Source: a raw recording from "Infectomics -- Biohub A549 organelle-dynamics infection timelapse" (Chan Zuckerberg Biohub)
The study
Live A549 human lung adenocarcinoma cells carrying fluorescent reporters were imaged in 3D over time on Mantis, a combined label-free and light-sheet microscope, under three conditions: uninfected, dengue virus (MOI 5) and Zika virus (MOI 5). With this marker set, 81 fields were filmed per condition, one well each.

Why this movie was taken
It is one field of the uninfected control well B2 (no virus or vehicle added), for comparison with infected wells B3 (dengue) and B4 (Zika). It was not chosen for what it shows and may be uneventful. Left panel: fluorescence, green = CAAX-mScarlet (plasma membrane), magenta = H2B-IFP (nucleus). Right panel: label-free phase of the same field, one plane. 0.260 µm per pixel; 11 frames, 120 min apart, from 5 h to 25 h after the other wells were infected (taking the archive's 'hours post perturbation' as the first frame). Fluorescence is a projection that may not span the cells' whole depth, shown with gamma 0.7 and fixed contrast; the brightest parts can saturate. Bleaching, drift and focus are not corrected. No channel reports infection. Fields of one well can overlap, so they are not independent replicates.

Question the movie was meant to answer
How do the shape, arrangement, membrane and nuclei of uninfected A549 cells look and change, if at all, over these 20 h?

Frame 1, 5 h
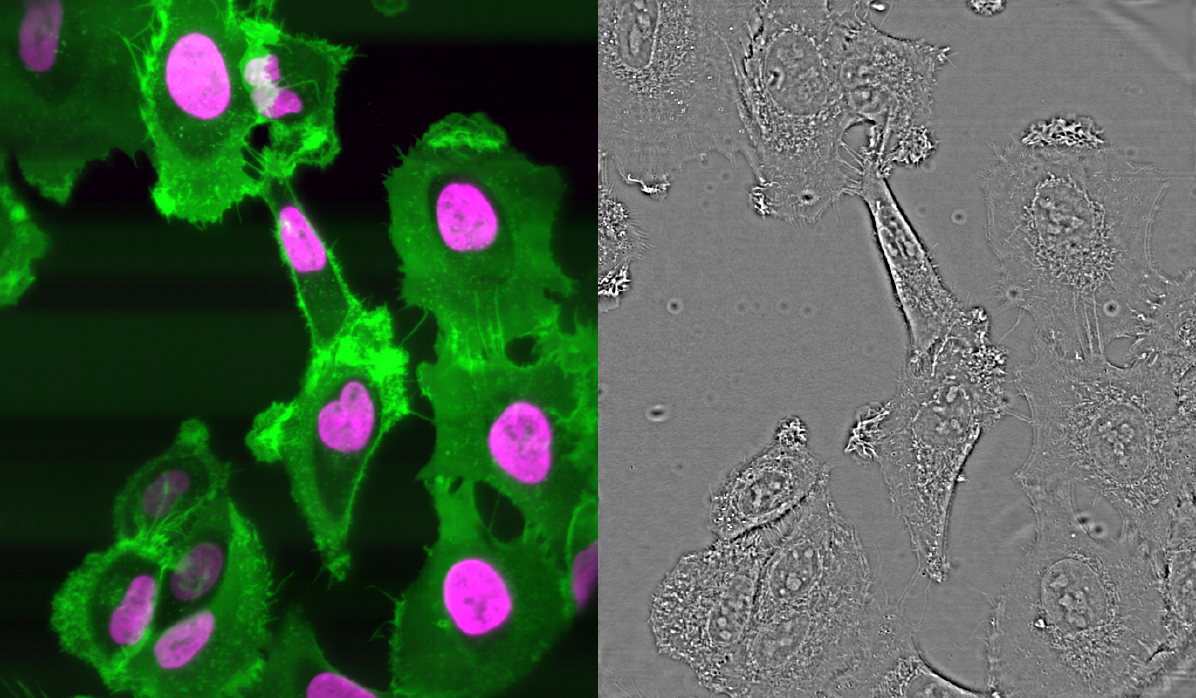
These A549 cells, an epithelial line from a lung adenocarcinoma, are in a sparse, actively motile interphase state. Their CAAX-mScarlet carries a lipid tail that anchors it mainly to the inner face of the plasma membrane, so signal rises where membrane folds or overlaps; H2B-IFP is built into chromatin and reports nuclear shape and division. In such cells, actin polymerization pushes lamellipodia and ruffles forward, while adhesions and myosin contraction hold and pull the cell body. This uninfected well asks how much cells move, divide and change shape without virus, the baseline for judging dengue and Zika.

Several cells are ruffling: CAAX is concentrated in crumpled edge patches that are also rough in phase, as at the free margin of the broad cell beside the gap. One narrow cell is stretched between two neighbours, probably under tension, and fine membrane threads link cells across gaps, either filopodia or retraction fibres. Elsewhere cells lie flat or in a compact group of four nuclei. Chromatin is uncondensed, with H2B-poor gaps that fit the nucleoli seen in phase, and no mitotic figure is evident. Two nuclei are irregular, one notched and one lobed beneath overlapping CAAX signal; one frame cannot distinguish inherent aneuploid-line variation from deformation or damage.

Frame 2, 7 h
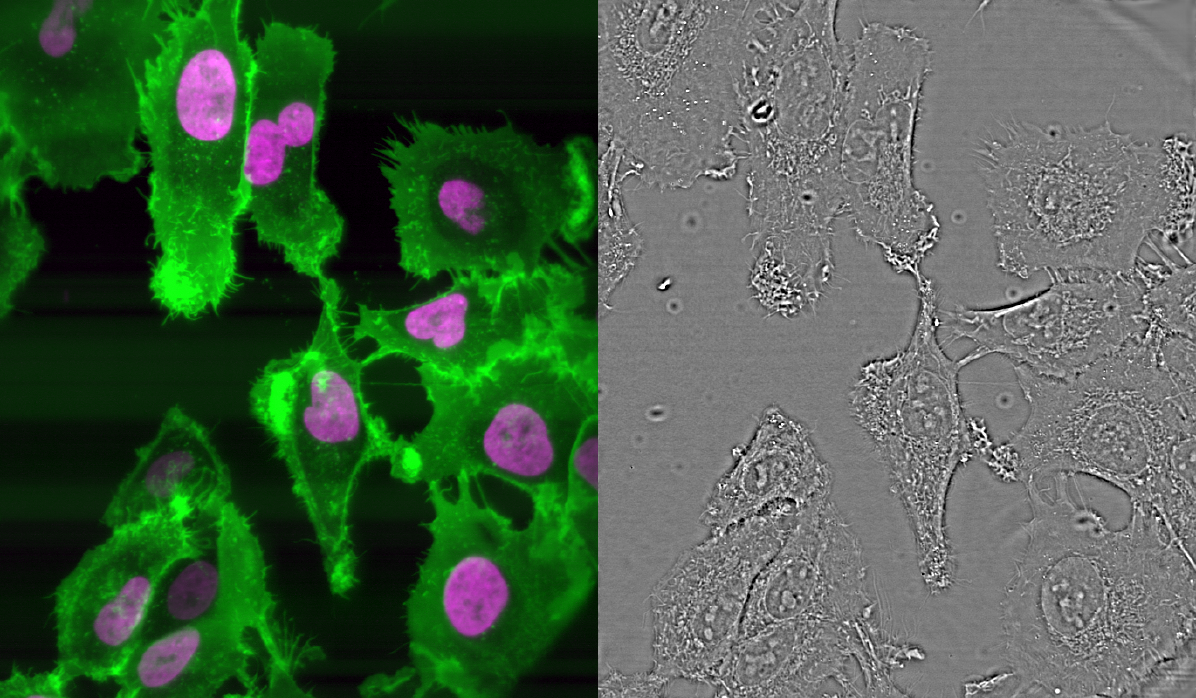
The cells are actively migrating and rearranging their contacts, as expected of actin-driven epithelial cells with open space around them. The tall cell near the top has sent a broad protrusion roughly 25 µm into the gap, with CAAX piled up and phase rough at its ruffling tip, while its nucleus shifted only about 5 µm, so the front probably leads and myosin pulls the body after it.

The stretched narrow cell is no longer in its bridging position. A cell with a lobed nucleus now lies between the two broad cells beside the gap. It may be the same cell, having released its hold and crossed about 40 µm, but two-hour sampling cannot confirm that. The spindle cell below now reaches upward with a thin process and ruffles on both sides. The upper broad cell has lost its edge ruffle and its H2B outline is about 40% smaller with one blurred side; as the cell is still broad and flat, part of its nucleus has more likely left the imaged depth than shrunk.

The spindle cell's nucleus is still notched and the lobed nucleus near the top still has two lobes, which favours stable irregularity over damage. No mitosis is evident.

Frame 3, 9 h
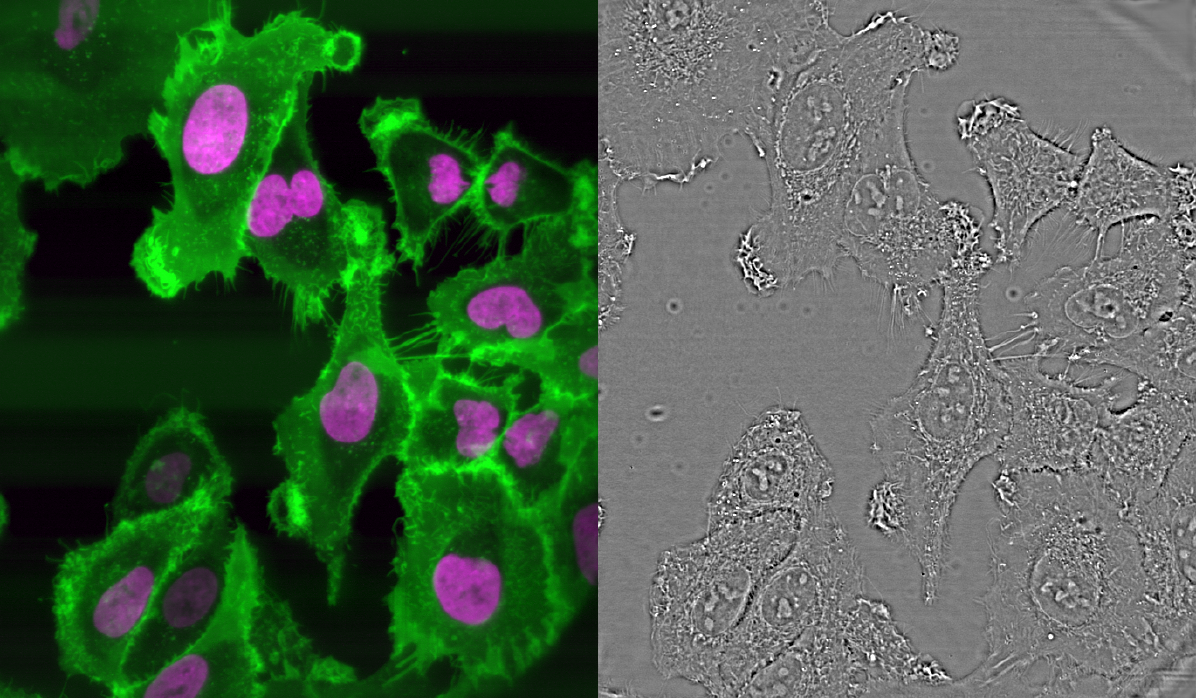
Two cells have probably divided since 7 h. The broad cell beside the gap and a cell in the cluster below it have each been replaced by a pair of smaller cells with small, irregular nuclei, a CAAX-rich boundary between them. In the upper pair the nuclei mirror each other, with tips pointing at a phase-bright body on the shared contact, probably the midbody, as in daughters just after cytokinesis. In the lower pair the two nuclei together carry the H2B signal of the parent at 7 h; the upper parent's nucleus was only partly captured, so its signal cannot be compared. Both parents were flat at 7 h, so rounding, mitosis and respreading would have to fit within two hours; this is fast but plausible, though no mitosis was caught.

The tall cell's nucleus advanced about 9 µm while its ruffling front gained no further ground, supporting front-first migration. Its neighbour with the two-lobed nucleus also moved forward, leaving a narrow rear. The other lobed cell withdrew about 17 µm from the spindle cell, which remains linked to it by straight threads, probably retraction fibres.

A previously smooth nucleus in the lower broad cell now has a shallow notch, so nuclear irregularity is not always a fixed trait.

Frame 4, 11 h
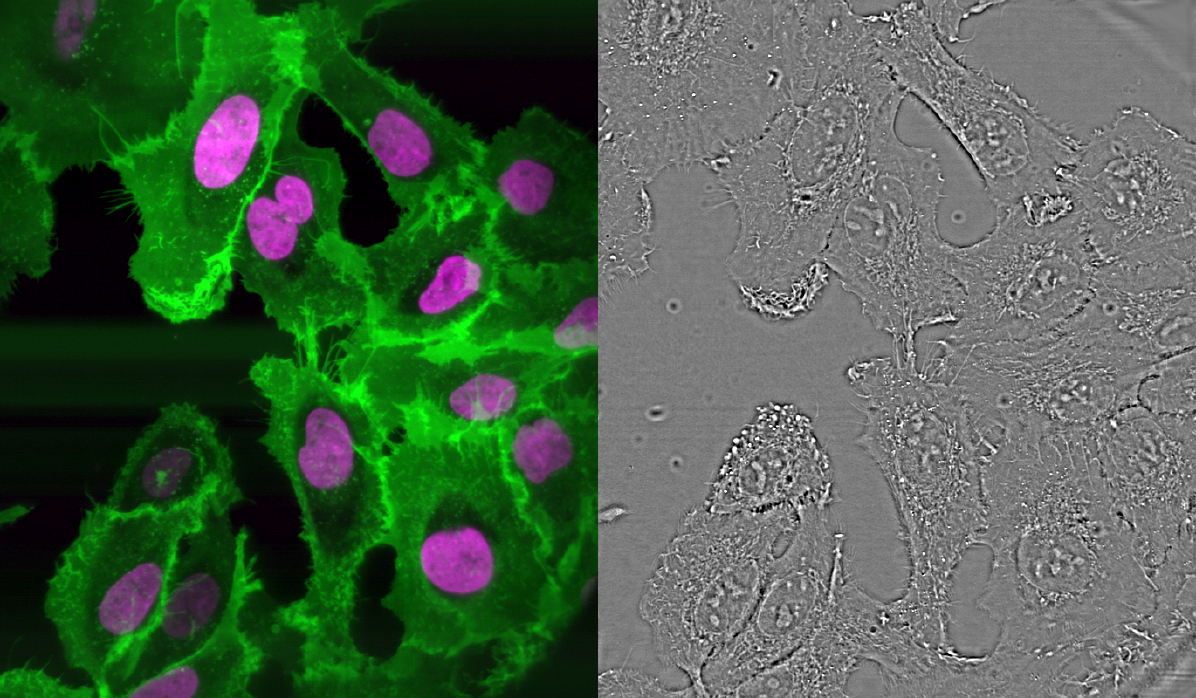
The two presumed sibling pairs are now respreading, which strengthens the case for division. In the upper pair, the nuclei have moved from about 16 to almost 35 µm apart and become larger and smoother, and the cells are broad and flat. The lower pair has also separated, from about 14 to 20 µm, with rounder nuclei. This fits daughters in early G1 whose chromatin is decondensing as they rebuild adhesions and crawl apart.

The gap is closing as cells trade contacts. The lobed-nucleus cell has reversed, its nucleus moving about 16 µm back toward the two-lobed cell, which has spread to meet it. The spindle cell has given up its upward process; its nucleus moved about 13 µm the other way, leaving membrane threads to the cells above, while its lower end broadened.

The lower broad cell's notch has smoothed out, so that one was transient, whereas the spindle cell's notch persists. The uppermost cell of the lower-left group now has a beaded, high-contrast margin in phase, perhaps blebbing or retracting.

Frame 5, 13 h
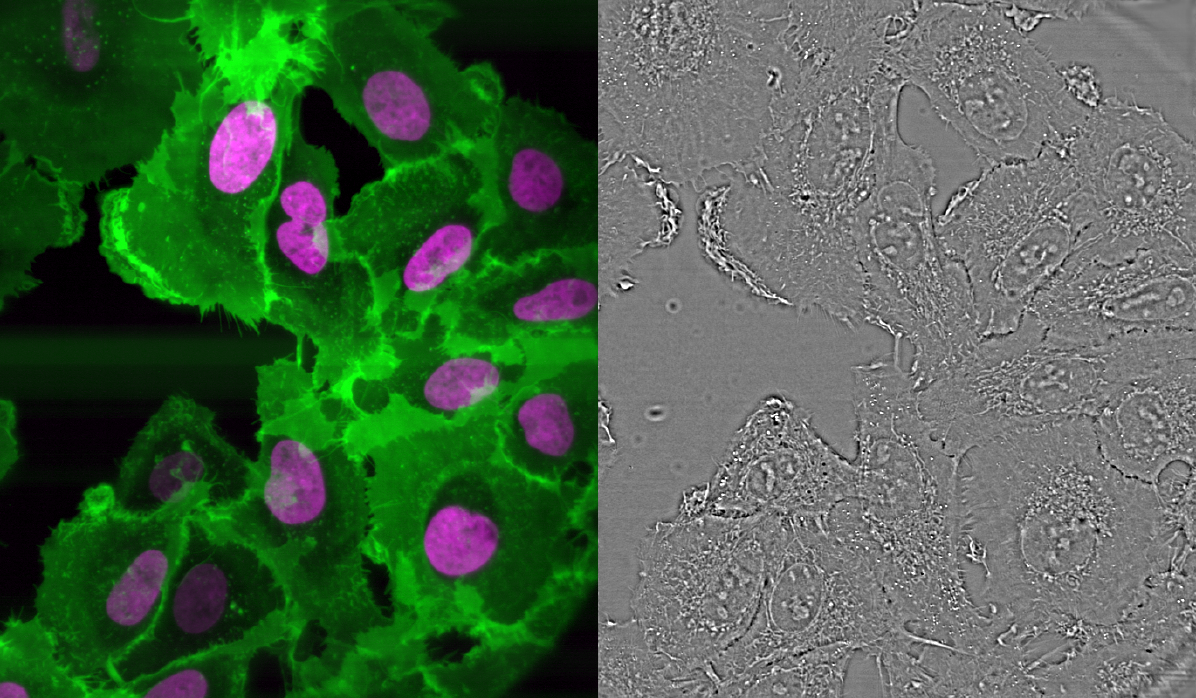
The uninfected cells are still repolarizing and closing gaps rather than migrating steadily. The tall cell has turned. The ruffled, CAAX-rich tip it was pushing into the open space is gone, with short, probable retraction fibres along the margin there, and a broad arc of ruffling has formed on its side facing the cell at the field edge, which ruffles back. Its nucleus has not followed, shifting about 4 µm the other way. Rac-driven actin assembly has probably moved to a new site, too recently for the body to follow.

The lobed-nucleus cell has advanced into the gap, laying a thin flap over the two-lobed nucleus, while its own nucleus has become a smooth oval. The two-lobed nucleus has swung into line with a clear waist, so its lobes persist but their arrangement changes. The spindle cell has shortened and widened, meeting the lower-left group, whose beaded upper cell has largely smoothed and spread; that state was reversible. The presumed siblings remain flat and slightly farther apart, and no mitosis is evident.

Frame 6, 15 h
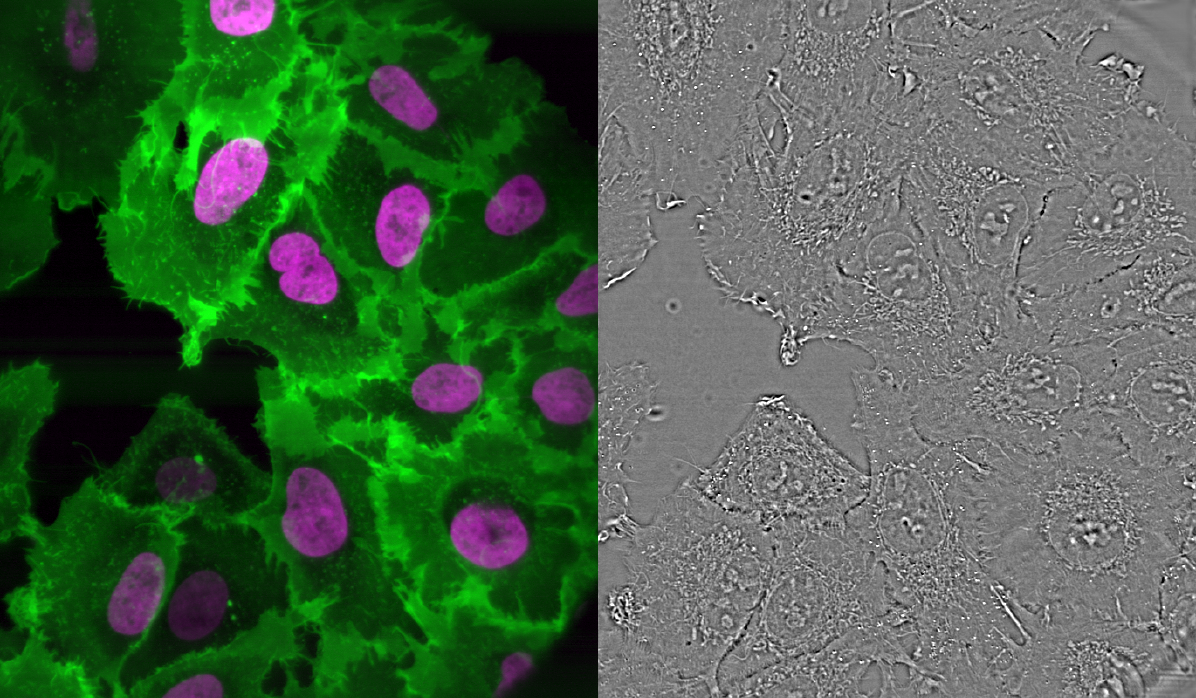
The uninfected cells are sealing the interior gap while ruffles at the open edge come and go. The cell whose nucleus became a smooth oval has filled the hole between the tall cell and the upper broad cell. Its nucleus moved about 13 µm that way, so front and body advanced together, and the upper broad cell's nucleus became narrower, perhaps from crowding or pulling.

The tall cell's arc of ruffling did not become steady migration: the arc has gone, leaving a spiky margin, and the opposing cell's ruffle has faded. The tall nucleus instead moved about 9 µm toward a ruffled lower tip, while another cell entered from above. The neighbouring two-lobed nucleus moved about 11 µm the same way, and its waist widened, so the lobes persist but deform.

The upper cell of the lower-left group is again rough in phase and more sharply triangular, probably thicker and contracting, so its smoothing at 13 h was temporary. The presumed siblings remain flat, and no mitosis is evident.

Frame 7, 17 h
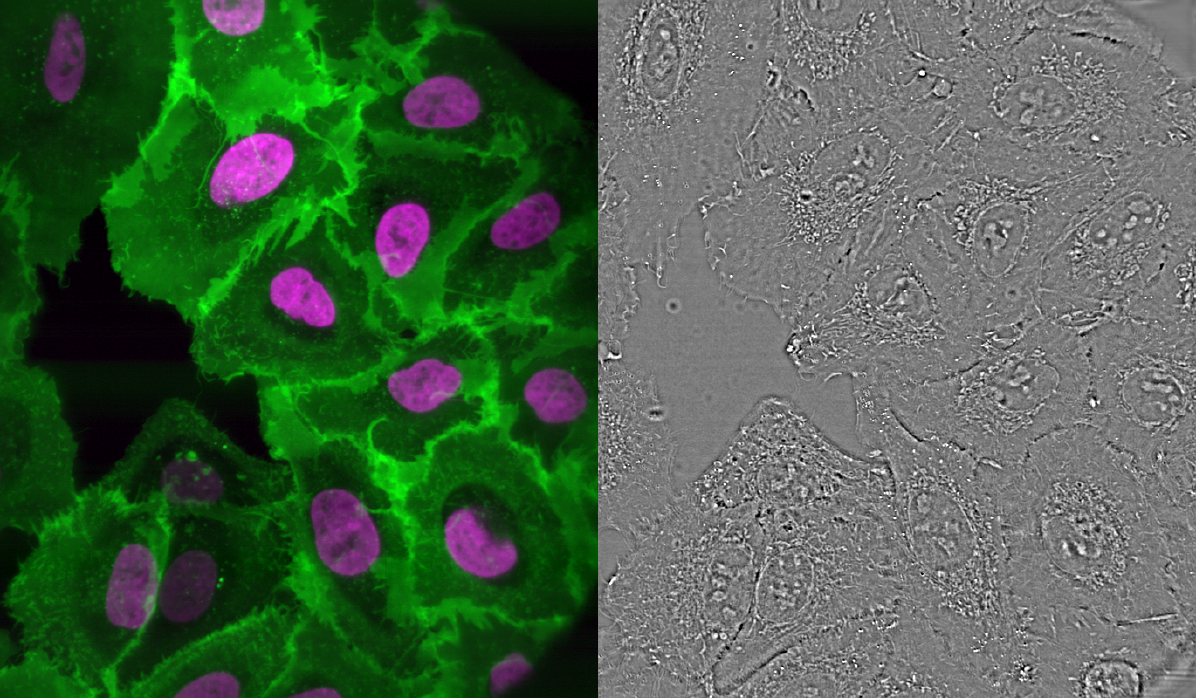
The uninfected cells are still closing the remaining gap, now by advancing from both sides. The tall cell's ruffled lower tip never became a lasting front: it has gone, and the tall nucleus swung back about 6 µm. The two-lobed cell has instead spread into that margin, its nucleus following by about 7 µm, so neighbours appear to take turns leading. From the opposite side, the cell at the upper field edge has flattened against the tall cell, its nucleus moving about 7 µm toward the gap.

At the outer edge, a cell's nucleus shifted about 10 µm toward open space as its lamella extended, a case of front and body moving together.

Nuclei also change height. The lower broad cell's H2B outline has become a crescent, but the missing side is blurred, total H2B has fallen by roughly a third since 13 h, and organelle-like granules show there in phase. Part of that nucleus has therefore probably tilted or lifted out of the imaged depth, perhaps over organelles, rather than simply folding inward. The two-lobed nucleus has a shallower waist and has also lost some H2B signal, so its new shape may be partly a change of angle. A cell at the bottom edge looks thicker in phase and may be rounding, but mitosis is not evident.

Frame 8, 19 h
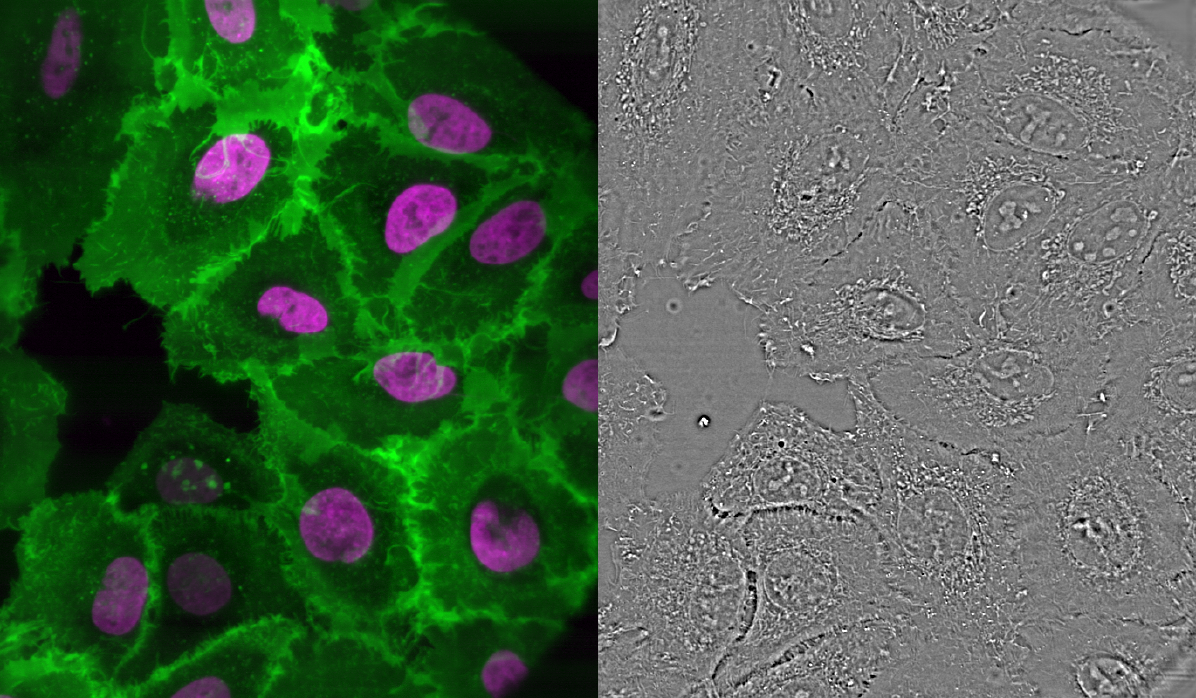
The uninfected cells are still closing the gap, now with two neighbours advancing together, so taking turns is not a fixed rule. The tall cell's lamella moved roughly 8 µm into the open space and met the large cell opposite, while its nucleus followed by about 5 µm. The two-lobed cell's margin advanced by a similar distance. Its H2B now shows a deep notch on one side, but phase shows the nuclear outline running on past it and total H2B has fallen again, so that part has probably left the imaged depth rather than folded in. The lower broad cell's nucleus is incomplete in the same way. Inside the sheet, the smooth oval nucleus moved about 7 µm the other way, so the sheet is not moving as one body. CAAX-rich threads and folds lie across the tall and upper broad cells' nuclei, probably overlapping neighbours' processes or surface folds.

The upper cell of the lower-left group did not join the advance. It remains rough, its CAAX puncta are more prominent, perhaps endosomes or lysosomes, and its lower border is scalloped in phase, suggesting tension or a partly opened contact.

The bottom-edge cell suspected of rounding is flatter and still in interphase, so mitosis was not under way.

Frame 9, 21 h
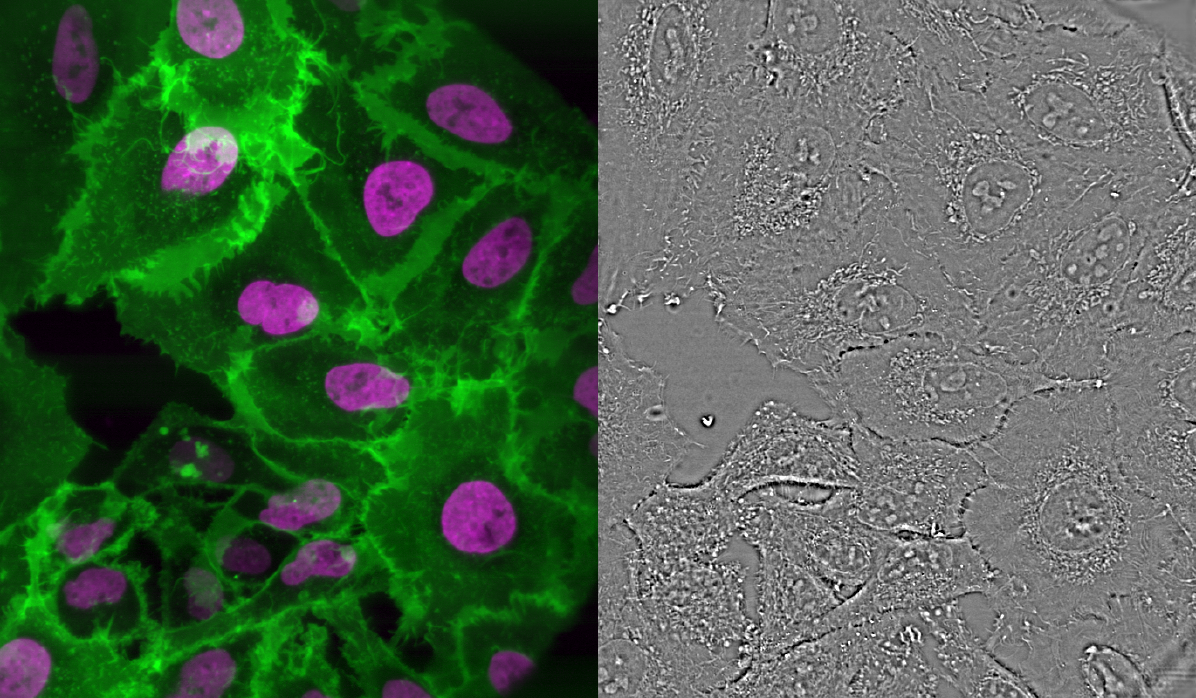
Three neighbouring uninfected cells have probably divided since 19 h: two of the lower-left group and the former spindle cell, now rounded in outline beside them. Three interphase nuclei have been replaced by three pairs of smaller, irregular nuclei in compact cells outlined by CAAX, with open spaces between some of them. H2B supports this strongly: the parents differed several-fold, yet each pair's summed signal matches one parent to within a few percent, as expected when sisters share inherited chromatin. Rounding and mitosis fell between frames, so arrivals from outside remain possible but unlikely. The different H2B levels argue against one recent common ancestor; shared local conditions or chance could explain the clustering.

The triangular cell did not divide. Its scalloped lower border has opened into a slit, perhaps because dividing neighbours pulled away, and its CAAX puncta now form fewer, larger clumps, possibly merged endosomes or lysosomes.

The gap keeps narrowing: the tall cell reached farther along the opposite cell, its nucleus following by about 8 µm, and the cell below the two-lobed one moved its nucleus about 13 µm gapward. The lower broad cell's nucleus is again a full round disc with over half as much H2B signal again as at 19 h, so the missing side has come back into the imaged depth.

